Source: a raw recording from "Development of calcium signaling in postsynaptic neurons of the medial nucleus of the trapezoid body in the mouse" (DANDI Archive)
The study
The medial nucleus of the trapezoid body (MNTB) is an auditory brainstem relay of glycinergic neurons, each driven by a giant glutamatergic synapse, the calyx of Held. The authors image calcium in brainstem slices from mice aged one day to three weeks, spanning hearing onset (about day 12), while giving transmitter receptor agonists or trains of electrical stimuli.

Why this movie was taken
It is one of many recordings covering different ages and receptors. NMDA, agonist of NMDA-type glutamate receptors, is applied to a slice from a postnatal day 7 mouse (sex not recorded). Widefield GCaMP fluorescence, brighter when calcium rises. Left: fluorescence, not corrected for bleaching. Right: dF/F against the first 40 s, roughly corrected for bleaching, smoothed, background not subtracted; black -5%, dark grey no change, white +15%. Paired light and dark edges there suggest tissue movement, slowly darkening cells may be bleaching, and horizontal bands or uniform shifts may be optical. Motion is not corrected. 100 frames, about 6 s apart, 0 to 594.9 s (every second raw frame, pixels binned 4x4). Scale, drug timing and dose are not recorded. Not selected for its content; it may be uneventful.

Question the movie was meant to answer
Does calcium in MNTB cells change when NMDA is applied at this age, and if so, where and when?

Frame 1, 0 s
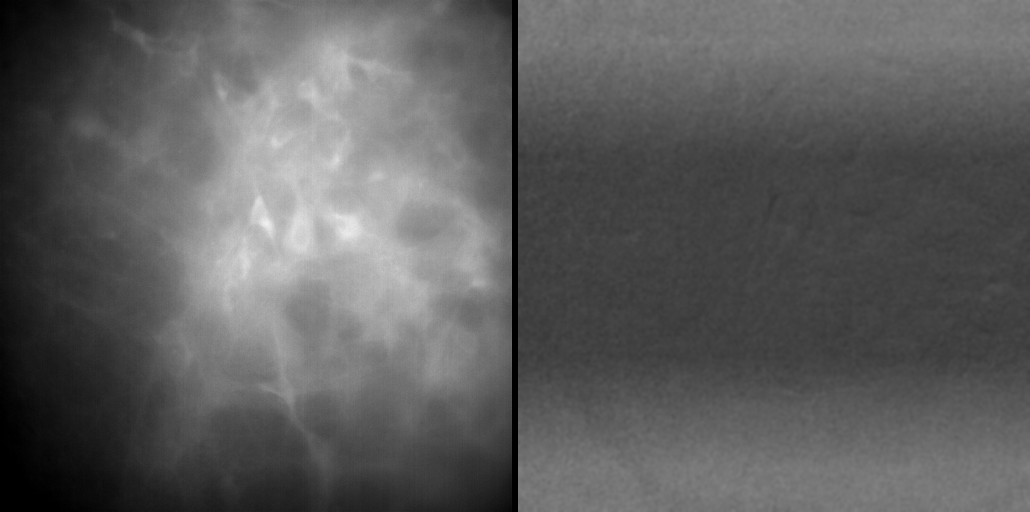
The MNTB neurons in this slice are near their resting calcium level, with no cell standing out as active in the dF/F view; its broad light and dark bands cross cells and neuropil alike, so they are probably optical. GCaMP fluorescence is uneven even at rest: a cluster of small bright bodies and thin branching processes lies in hazy neuropil, among rounded dim profiles. Brightness here mixes indicator expression, focus depth and resting calcium, so the bright cells need not be the most active. The dim profiles could be weakly expressing principal neurons, with some perhaps vessels, and the branching processes could be dendrites or glia.

In the working circuit, a calyx of Held wraps each principal neuron's soma and releases glutamate, and the neuron relays this as glycinergic inhibition. At P7, before hearing onset, calyces are known from other work to be still maturing and postsynaptic NMDA receptors abundant. These channels admit calcium, but magnesium blocks them near resting potential, so bath NMDA may need depolarization to act fully, and voltage-gated channels could then add calcium. A direct response should raise fluorescence within somata and dendrites, probably over seconds to tens of seconds as drug arrives, while buffering and extrusion by pumps would oppose it.

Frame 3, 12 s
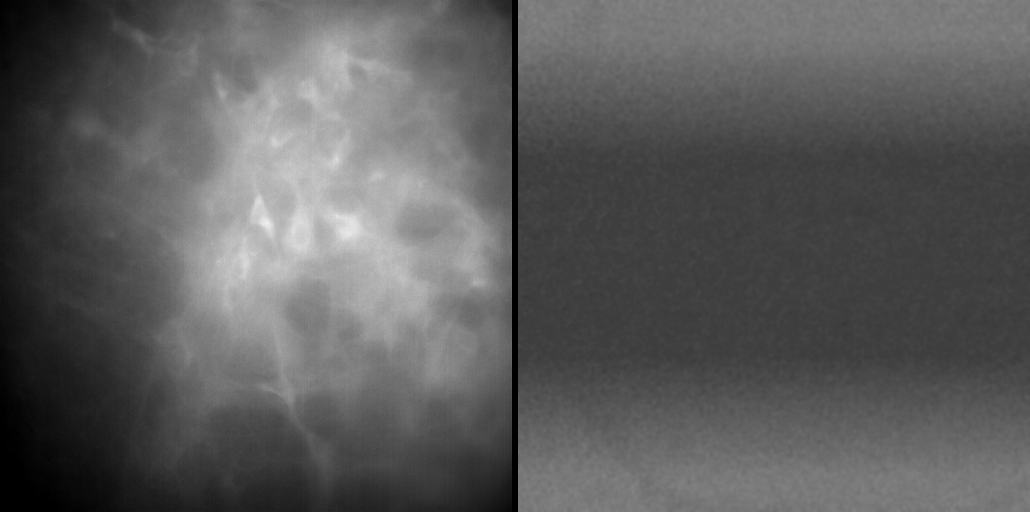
The MNTB neurons show no calcium change over these 12 s: no soma, process or patch of neuropil brightens in dF/F, and the bright cell bodies and branching processes look the same in raw fluorescence. The faint edge-like relief around some cells at the start fades by 12 s, which fits a slice drifting slowly toward the position it holds in the reference rather than calcium leaving those cells, since a calcium fall would darken whole somata instead of their borders.

This interval lies inside the 40 s reference period, so steadily elevated calcium would also read as no change; the flat signal shows stability, not how low resting calcium is. Large spontaneous transients are absent at this sampling, though brief ones could fall between frames about 6 s apart. Either NMDA has probably not yet reached the cells, or it has not yet opened enough receptors to raise calcium detectably.

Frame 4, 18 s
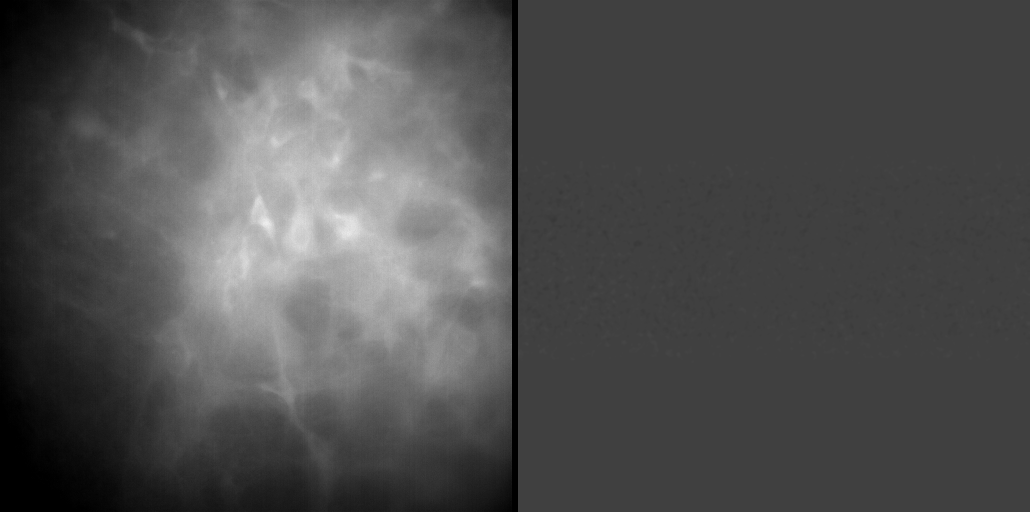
The MNTB neurons still show no calcium response: the bright cell bodies, branching processes and dim rounded profiles keep their relative brightness in raw fluorescence, and no soma or dendrite stands out in dF/F. The broad bands present at 12 s vanish within 6 s, having ignored the borders between cells and neuropil. That supports the earlier reading that they are optical, since calcium leaving cells should follow somata and dendrites.

The almost featureless dF/F at 18 s is probably because this frame lies at or very near the reference value, so it is not evidence of unusually quiet cells. The better evidence is that no cell-shaped difference separates 12 s from 18 s. Calcium entry and extrusion therefore seem balanced in the visible cells, within what this widefield signal can detect. Whether NMDA is present yet cannot be told; if it is, it has not produced a detectable net calcium rise.

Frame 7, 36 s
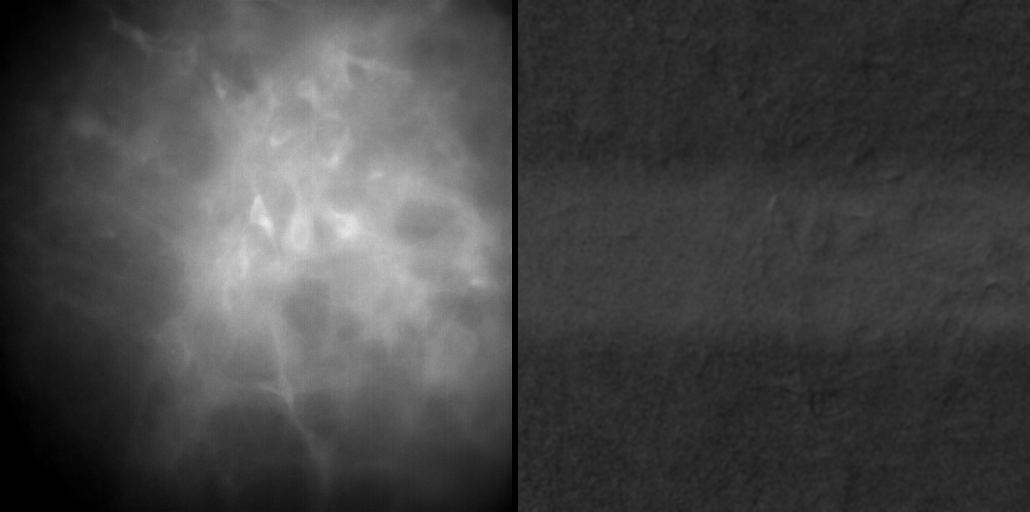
The MNTB neurons still show no calcium rise, with no soma or dendrite filling with signal by 36 s. What builds up instead is a thin relief along cell borders and the branching process, absent at 24 s, faint at 30 s and clearer at 36 s. Its light and dark edges lie side by side, as expected from a slice that keeps drifting slowly past its reference position; calcium entering a neuron should brighten its cytoplasm as a whole.

The slight dimming above and below the central cells and the returning bands again ignore cell borders, so they are no evidence of calcium extrusion. They could hide a change of a percent or two in those strips, but the central tissue is free of them and stays within about 0.2% of its reference. NMDA receptors have therefore driven no detectable net calcium entry there, and whether the drug has arrived remains unknown.

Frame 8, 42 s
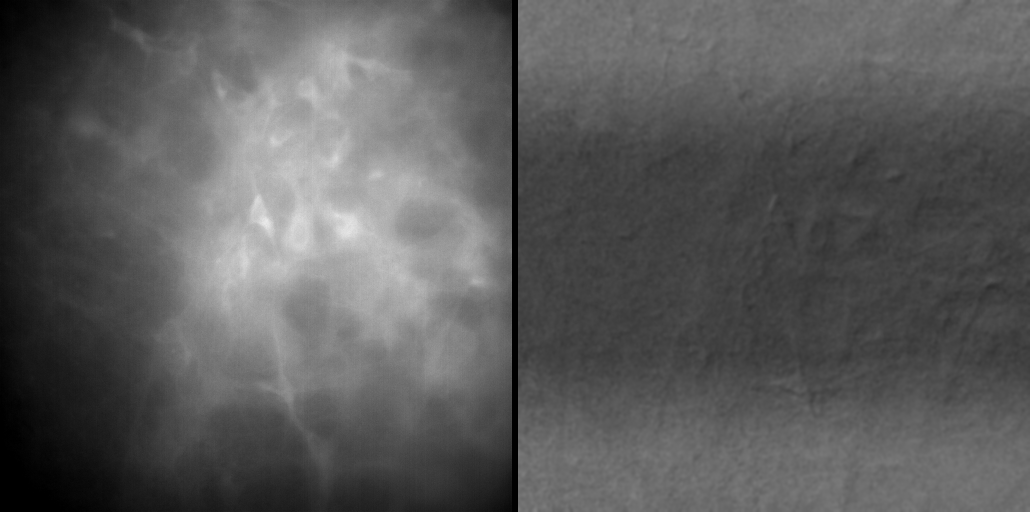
The MNTB neurons show no recognisable calcium response at 42 s, the first frame after the reference period. The strips above and below the central cell cluster brighten by about 5% within 6 s, but they run straight across somata, neuropil and the dim tissue at the side. A response carried by NMDA receptors should instead vary with receptor density and membrane voltage, picking out somata and dendrites, so this is almost certainly an optical fluctuation. It brings the strips back to roughly the level they had at 0-12 s.

The central cells lie between the strips and stay within a few tenths of a percent of their reference, so only cells under the strips could hide a response of a few percent. The relief along cell borders and the branching process persists with the same paired edges, consistent with a slightly displaced slice. Faint dark patches near the bright somata are too weak to read as falling calcium. NMDA has either not arrived or not yet driven a detectable rise.

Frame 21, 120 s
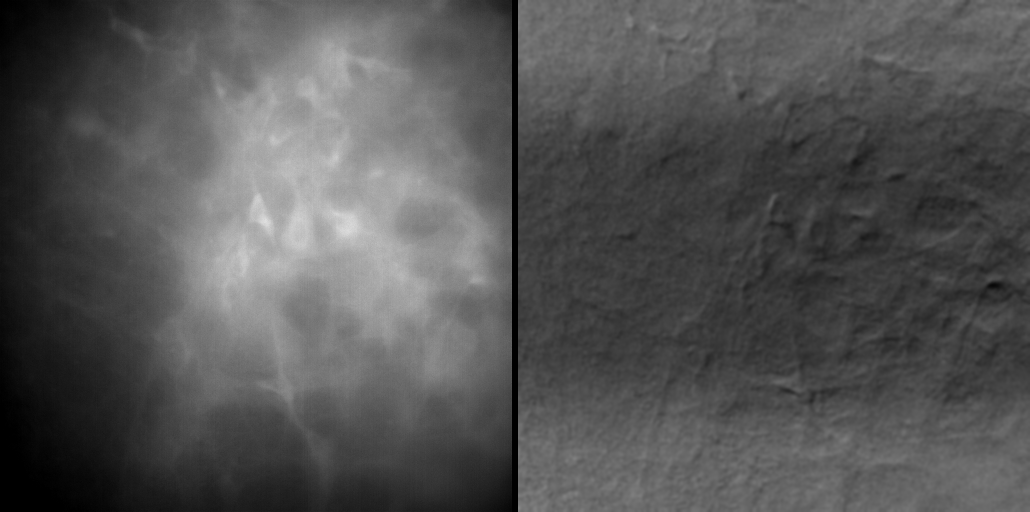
The MNTB neurons still show no recognisable NMDA response by 120 s: no soma or dendrite brightens as a unit, and the bright cell bodies keep their relative brightness in raw fluorescence. The paired edges along somata and processes instead deepen gradually from 54 s to about 108 s, then change little, consistent with a slice that drifts by a small fraction of a soma and then slows.

One large dim oval profile beside the bright cluster seems to darken across its interior from about 66 s. Once the drift is followed, however, the oval loses no more brightness than the tissue around it, so displacement of a dim profile explains this better than falling calcium. NMDA receptor opening should in any case drive the opposite change.

The broad bands persist but still ignore cell borders and leave the central tissue almost untouched. There, labelled and side tissue have drifted down together by less than 1%, so even a uniform calcium rise of a percent or more should have shown.

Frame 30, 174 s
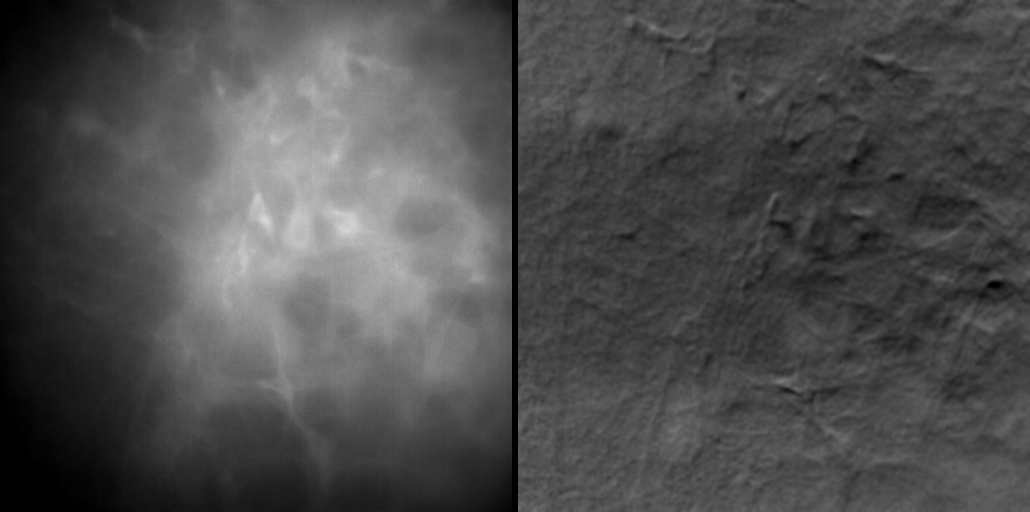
Calcium probably begins to rise in two individual MNTB cells or patches at 174 s, while the rest of the tissue stays quiet. A soft, roughly soma-sized patch brightens beside the lower border of a dim rounded profile below the bright cluster, and another appears near the lower left edge of the labelled area. Both gain about 1% or more over the tissue around them within 6 s and are filled rather than paired edges, as expected if calcium fills somata lying out of focus. They remain when the drift of the slice is followed, so displacement does not explain them, though one frame is too little to call an NMDA response.

The bright somata show no matching rise. The lower branch of the process gains a light edge from 156 s, more like displacement than filling. The broad bands vanish by 138 s, return by 156 s and weaken again by 174 s, regardless of cell borders, so their optical origin still holds.

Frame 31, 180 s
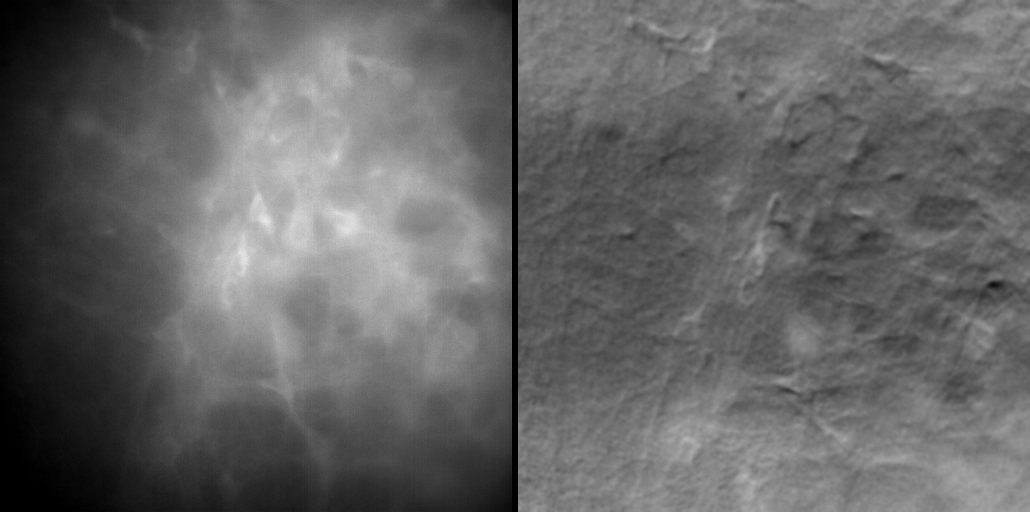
Calcium is now very probably rising in a subset of MNTB cells, the first change here that looks like an NMDA response. Within 6 s, the patch below the bright cluster becomes a compact, soma-sized glow, and a rounded body toward the right edge brightens inside its outline. Small spots light up in the dim tissue below and to the left, and the irregular process under one bright soma fills along its length, gaining about 5% where nearby haze gains about 3%. These are filled shapes rather than paired edges, and the raw fluorescence brightens to match, so displacement explains them poorly.

The likely cause is calcium entry through NMDA receptors, perhaps amplified by voltage-gated channels once cells depolarize; the process could instead be glial, responding indirectly. The large dim oval profile gains slightly less than the haze around it, as expected if it only passes on light from its neighbours; it may be a vessel or a weakly expressing neuron. The bands at top and bottom return as well, but the central tissue lies outside them and still gains about 3%.

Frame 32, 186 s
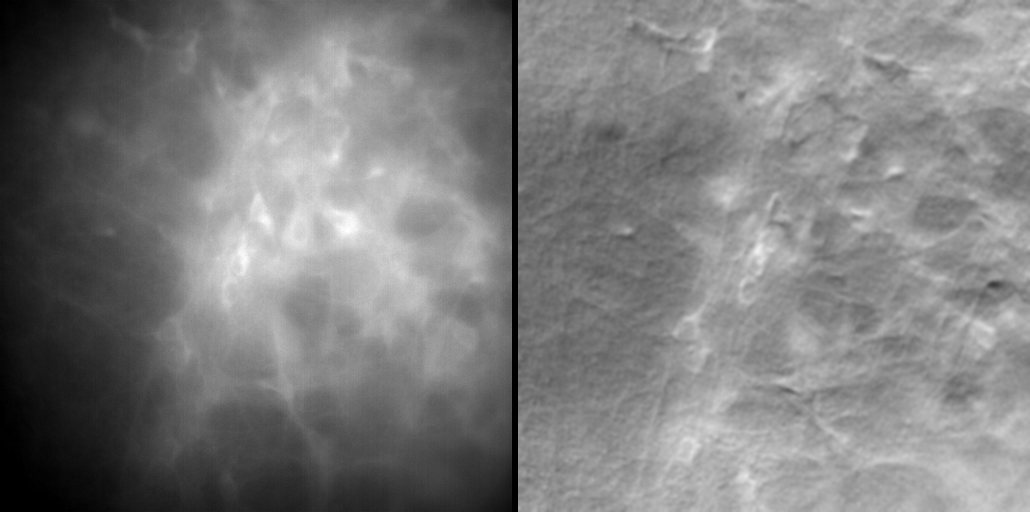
The calcium rise is spreading: within 6 s, more bodies and processes in the labelled part of the MNTB brighten, which strengthens the case for an NMDA response. A soft patch beside the bright cluster lights up, the bright soma nearest the large oval joins in, gaining about 6% where nearby haze gains about 4%, and the irregular process brightens further. Small bodies above and to the right of the cluster turn from dark or faint to bright, with a matching gain in raw fluorescence. Some keep a dark edge, so displacement still contributes there.

The haze between cells also brightens, more than the poorly labelled tissue to the side, as expected if dendrites and out-of-focus cells take up calcium. The side tissue rises about half as much and over the same frames while the bands hold steady, so it more likely receives scattered light from responders, or responds weakly itself, than shows an optical shift. The compact patch below the cluster now stands out less because its surroundings have caught up; it responded early. The staggered onset could reflect drug diffusion or differing depolarization and relief of magnesium block. Several dim profiles, including the large oval, remain relatively dark.

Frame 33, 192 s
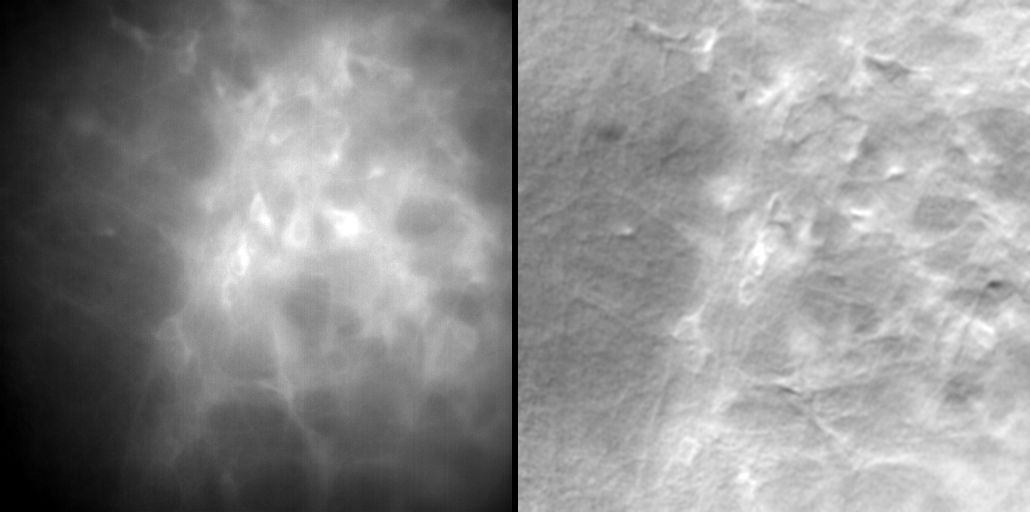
The calcium rise strengthens and becomes regional: the central labelled MNTB tissue gains about 3% more within 6 s, twice the gain of the poorly labelled tissue alongside. A purely uniform optical shift would not produce that difference, so net calcium entry into many neurons and dendrites, sampled together by the widefield haze, is the better explanation. The labelled tissue toward the upper edge gains as much as the centre while the bands stay constant, so the response reaches there too.

Local responses grow on top of this. The irregular process brightens again, a soft patch lights up beside a small dim profile in the bright cluster, and patches above and below the large oval intensify. The oval and other dim profiles lighten too but stay darker than their surroundings, so light from responding tissue above, below or beside them could account for their gain.

Ongoing growth suggests that calcium entry still outpaces extrusion, probably as more NMDA receptors open and depolarization relieves magnesium block. Action potentials could contribute; glutamate from calyces is less certain as a source, because in young rat slices NMDA receptors on the calyx itself reduce release (PMC5541344).

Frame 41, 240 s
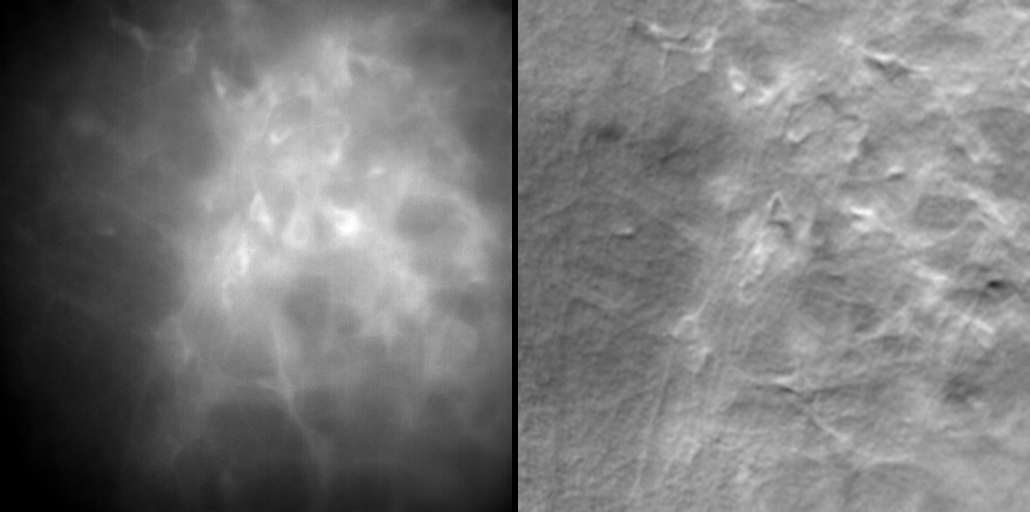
The calcium response crests at about 198-204 s, some 25-30 s after its first patches, and then declines gradually, so removal and buffering of calcium now outweigh entry in the labelled MNTB tissue. From a peak about 12% above its level just before the rise, the central tissue loses about 30% of that gain by 240 s, and raw fluorescence dims with it. The poorly labelled side tissue falls in step just as it rose in step, so most of its fall is probably fading light from the responders, with some bleaching.

Recovery is incomplete: the irregular process, patches around the large oval and a body toward the right edge still exceed their surroundings. One small body above the cluster lights up only at 198 s, about 24 s after the first responders, and stays bright. Some cells may therefore retain calcium, although edge relief from displacement persists too. The dim profiles darken as the haze fades, which supports scattered light as the source of their earlier gain.

Pumps, sodium-calcium exchange and mitochondria probably clear the calcium, while receptor desensitization or drug washout may reduce entry; the movie cannot separate these.

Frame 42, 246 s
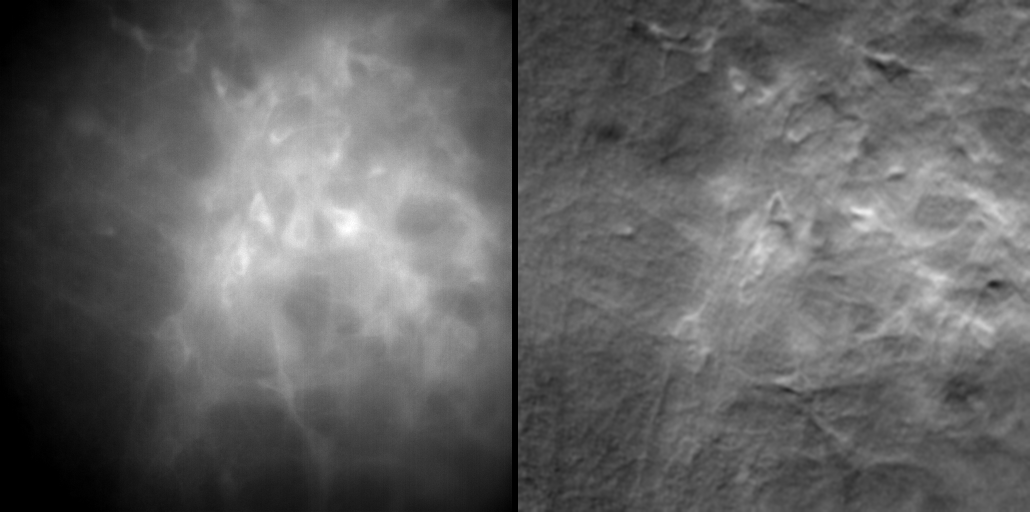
The MNTB cells start no separate calcium event over these 6 s, and the response keeps declining. The central labelled tissue falls from about 7.2% to 6.5% above its reference, the same slow pace as in the preceding frames, so clearance still modestly exceeds any residual entry. The irregular process, the patches around the large oval and those toward the right edge keep nearly the same contrast against their immediate surroundings, although edge relief from displacement still contributes to some of them.

The tissue toward the upper and lower edges darkens by about 5%. This fall crosses somata, neuropil, the branching process and the poorly labelled side tissue together, so it is the recurring optical banding and not sudden calcium extrusion. Pumps and exchangers would have no reason to act in straight strips that ignore cell borders. The central tissue lies outside these strips, so its recovery can still be read there.

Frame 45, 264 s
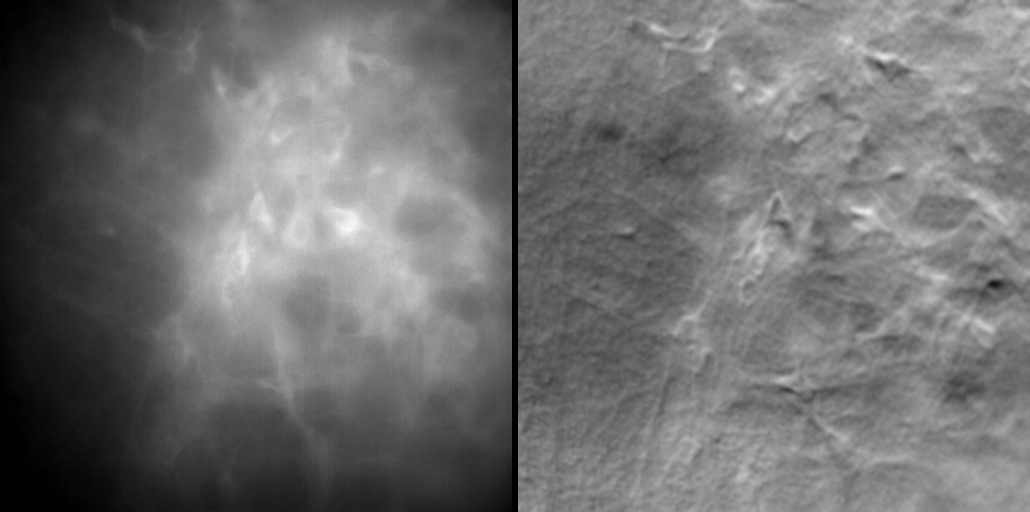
The MNTB cells continue to clear calcium, now more slowly: over these 18 s the central labelled tissue loses just under 1%, and the soft patch below the large oval and the haze around the irregular process fade with it. The step from one frame to the next is small, so removal probably only modestly exceeds any remaining entry through NMDA receptors or voltage-gated channels. Thin, edge-like relief along somata and processes stands out more as the haze fades, but the broad central gain, still more than half of its peak, is far too diffuse to be displacement.

The upper and lower strips brighten within 6 s, by 252 s, reversing their earlier fall. They again cross labelled neurons and side tissue alike, so this is optical and not a second response. A small dark spot near the right edge deepens slightly; it is too compact and edge-like to read as calcium falling in a whole soma, and small movement is likelier.

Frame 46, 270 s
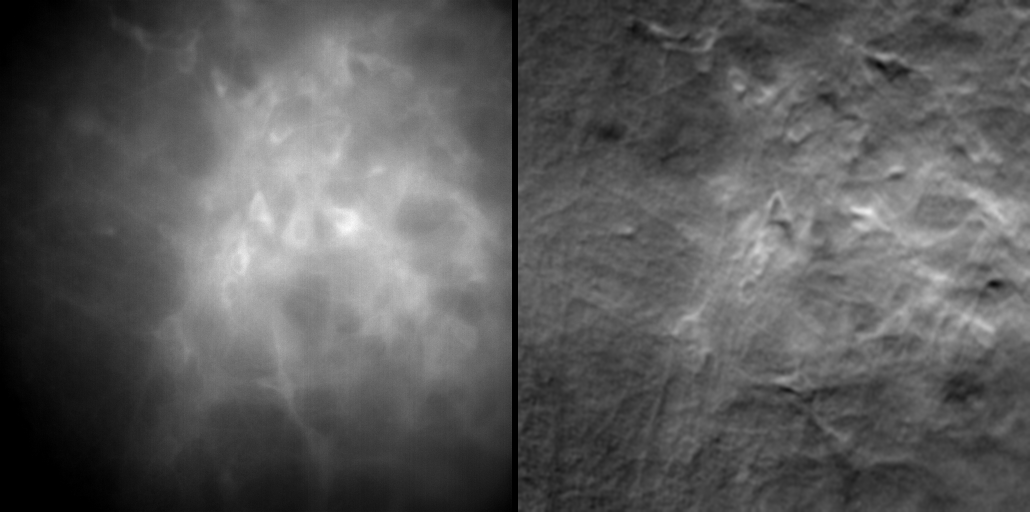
The MNTB cells show no new calcium event in these 6 s, and the remnant of the response persists. The irregular process, the bodies beside it and the patches around the large oval keep their shape and nearly the same local contrast, and the central labelled tissue changes by only about 0.1%, as expected if slow clearance and any residual entry through NMDA receptors are close to balance on this timescale.

The upper and lower strips darken again by about 5%, taking somata, neuropil, the branching process and the poorly labelled side tissue down together, so this is the optical banding returning, not calcium extrusion. The patches toward the right edge and the haze around the irregular process seem to stand out slightly more than at 264 s only because the tissue above and below has dimmed.

